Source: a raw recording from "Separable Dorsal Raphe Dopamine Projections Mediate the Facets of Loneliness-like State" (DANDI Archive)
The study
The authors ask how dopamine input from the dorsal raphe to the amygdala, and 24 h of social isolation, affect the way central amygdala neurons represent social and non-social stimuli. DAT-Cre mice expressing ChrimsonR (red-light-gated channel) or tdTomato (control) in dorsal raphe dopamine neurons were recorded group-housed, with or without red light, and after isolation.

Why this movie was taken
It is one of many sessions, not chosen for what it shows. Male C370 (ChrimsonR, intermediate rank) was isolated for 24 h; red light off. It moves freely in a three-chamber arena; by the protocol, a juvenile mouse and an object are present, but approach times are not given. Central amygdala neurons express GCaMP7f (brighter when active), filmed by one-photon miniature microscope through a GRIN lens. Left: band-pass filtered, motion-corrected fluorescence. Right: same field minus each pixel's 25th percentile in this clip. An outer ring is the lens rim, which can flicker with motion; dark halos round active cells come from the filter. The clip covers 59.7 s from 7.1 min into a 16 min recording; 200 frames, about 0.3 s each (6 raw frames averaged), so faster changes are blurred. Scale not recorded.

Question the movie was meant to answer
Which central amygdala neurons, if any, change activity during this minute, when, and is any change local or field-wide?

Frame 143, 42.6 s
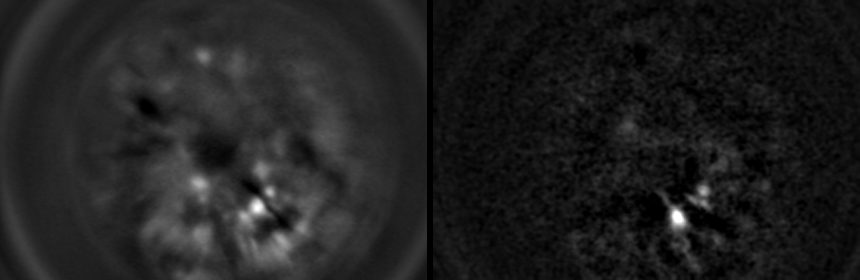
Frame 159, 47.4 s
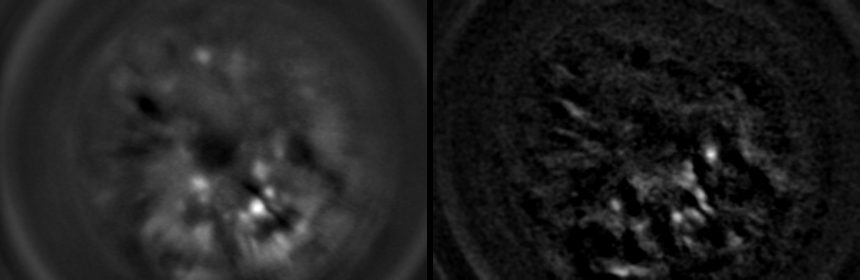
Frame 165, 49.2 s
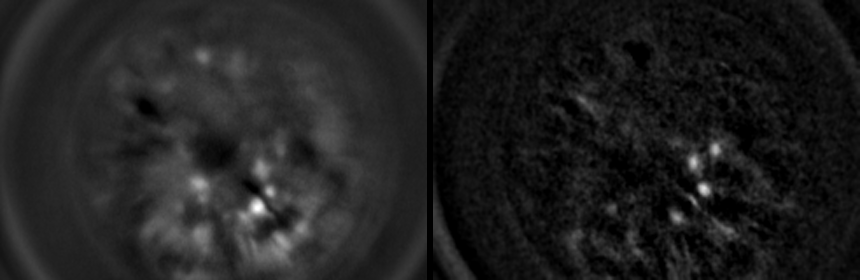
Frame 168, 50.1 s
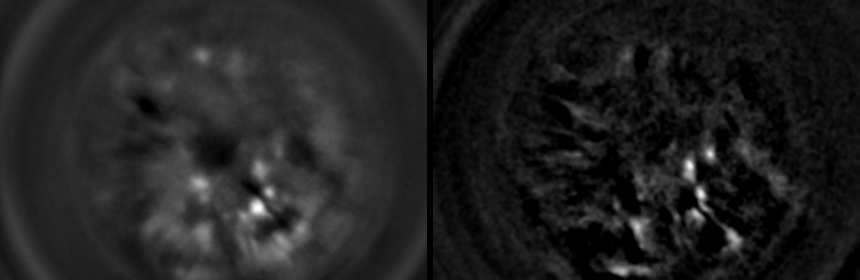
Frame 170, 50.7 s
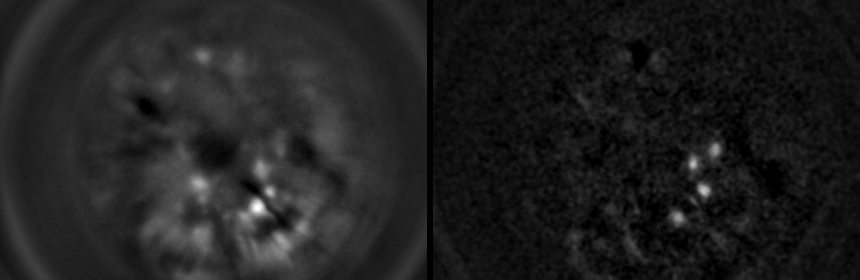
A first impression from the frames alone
Far neuron falls below its pre-bout level after two long bouts, which the percentile baseline may not explain. Frames: the site is not dark at 4.5-5.1 s, before the first bout. A round, roughly cell-sized dark patch sits there at 42.6, 45.9, 47.4, 49.2, 50.7 and 57.9-59.1 s, with hints from 33.9-35.7 s. My notes put this down to a baseline raised by the bouts. But the bouts last roughly 6-31 s, well under half the clip, so the 25th percentile should still fall among resting frames. Late rest therefore looks lower than early rest. Inference: the cell may have fired tonically before the bouts and been silenced afterwards (afterhyperpolarisation, local inhibition or loss of drive). Local bleaching, a small focus change or the halo of an adjacent source could also lower the site, the halo most plausibly after 56.5 s.

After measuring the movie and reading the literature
Dimmer late level may be unfinished calcium decay
A brain cell looks slightly darker late in the minute than before its two long bursts, most likely because its calcium glow was still fading when the clip began, though silencing of the cell or a drift affecting bright spots cannot be ruled out.

What could not be tested comes first. The clip is a 60 s excerpt, so nothing shows what the cell did before 0 s, and no spikes were recorded. The movie was already band-pass filtered, which removes uniform bleaching, and each frame averages six. Excerpting alone could produce this finding by starting mid-decay; the percentile panel exaggerates it; frame averaging could not create a fall lasting seconds.

One cell of one examined here shows the fall. At 47-50 s it lies 3.7 units below its 2.4-5.1 s level after regressing out local movement, against a maximum of 42.5. Of the other listed moments, 42.6 s is mostly a 0.7 px displacement, 45.6 s is matched or exceeded by 11 of 56 control sites, and at 57-59 s the main loss lies beside the cell and is unexplained. The black patches mislead: 48% of the cell's pixels are already clipped at 3.9-5.4 s.

My preferred reading, at 55-60%, is that the early level was not rest. The trace falls from its first frame, at 1.70 units per second and then 0.69 up to 4.2 s. After bout 2 it sinks from 103.5 at 7.8 s to 95.0 at 29.1 s. Bouts occupying under half the clip does not make the remaining frames rest, because decay fills much of the time between them.

Several measurements go against me. Bout 2's 8 s time constant predicts 99.6 at 4.2 s where 98.1 is seen; only 3 of 7 later passages through the same level fall as fast; the match to the last bout worsens after movement regression; and the slope over 2.1-5.4 s is flat, although that includes the next upturn. The one-floor model fits at the noise only with a 5 s or shorter decay.

In the group-housed session what is probably the same cell falls by 3.4, with site identity uncertain by about 6 px. This speaks against isolation being required; it does not separate slow decay from recurrent silencing. Bright spots also raise a caution: 3 of 7 bright control sites fall at least as far, so bleaching, focus or residual movement keeps 15-20%. Across six clips, 17 of 61 sites end lower and 21 of 61 higher.

The nearest paper opened, on negative deviations from tonic baselines, already gives the general caution. Passages read in the source paper do not address this. Silencing is therefore unsupported rather than disproved. Rest measured at least 30 s after any bout across the full 16 min would decide it.

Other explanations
1. Early tonic firing, later silencing (afterhyperpolarisation, inhibition, loss of drive): about 15%. Not excluded. The group-housed repeat argues against isolation being needed but fits recurrent silencing equally well. Recovery from the dip is not testable because bout 3 interrupts it.

2. Bleaching, axial focus or residual non-rigid motion acting on bright resting spots: about 15-20%, raised. 3 of 7 bright controls fall 3.7 or more at 47-50 s: (168,260) -6.8, (183,199) -4.2, (207,257) -4.2; the other four are +9.6, +0.6, -0.2 and -0.8. All three fallers lie near active cells, so their own activity or halos may be responsible. Against bleaching alone: levels turn up again and the group-housed clip also starts high. Band-pass filtering prevents a field-wide bleaching test, and no measurement isolates focus.

3. Lateral motion: explains most of 42.6 s and part of 45.6 s; regression leaves -3.7 at 47-50 s.

4. Percentile baseline and black clipping: exaggerate the patch but do not make the raw-panel difference.

5. Neighbour halo after 56.5 s: cell-derived halo about 3.5%, neighbour +7, predicted about -0.25. Too small; the left lobe at 57-59 s stays unexplained.

Remainder (about 10%): unlisted or mixed causes.

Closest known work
Nearest: PMC7815594 (opened, keyword passages). Slow indicators give tonically active neurons a raised baseline, so inhibition appears as negative deviations. Same: the reference may not be rest. Differs: zebrafish data and simulations; no central amygdala, no post-bout test. Left as new: only one cell's small fall, seen in two sessions, with cause unsettled.

PMC5871355 (opened, keyword passages): CNMF-E models traces as non-negative events decaying above a constant baseline, the form of my single-floor test. Method only.

PMC11201618 (opened, keyword passages): CeA slices, medium afterhyperpolarisation measured within 100 ms; cites a prominent slow AHP in a subset of bursting neurons. Makes silencing possible; no in vivo calcium.

PMC8730529 (not opened, abstract only): hippocampal slow AHP up to 30 s.

PMC9093741 (opened, keyword passages): no bearing beyond slow indicator decay.

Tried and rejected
Global shift: the first attempt failed on an unsupported argument; gradient regression gave near-zero global but up to 1 px local shift. Common-tau fits over five decays: implausible floors, discarded. Short-segment exponential asymptotes: poorly constrained. Frame noise of 0.84 included the signal slope; second differences give 0.40, so my earlier "within noise" holds only for tau 5 or below on the unregressed trace. Two floors against one: one fits better at 3 of 3 taus, but mainly because it is the more permissive model. Two overlapping cells: not needed, since shift correction moves the drop from x208 to x205, but not excluded. Withdrawn from my first version: "no dip and recovery" as evidence against silencing.

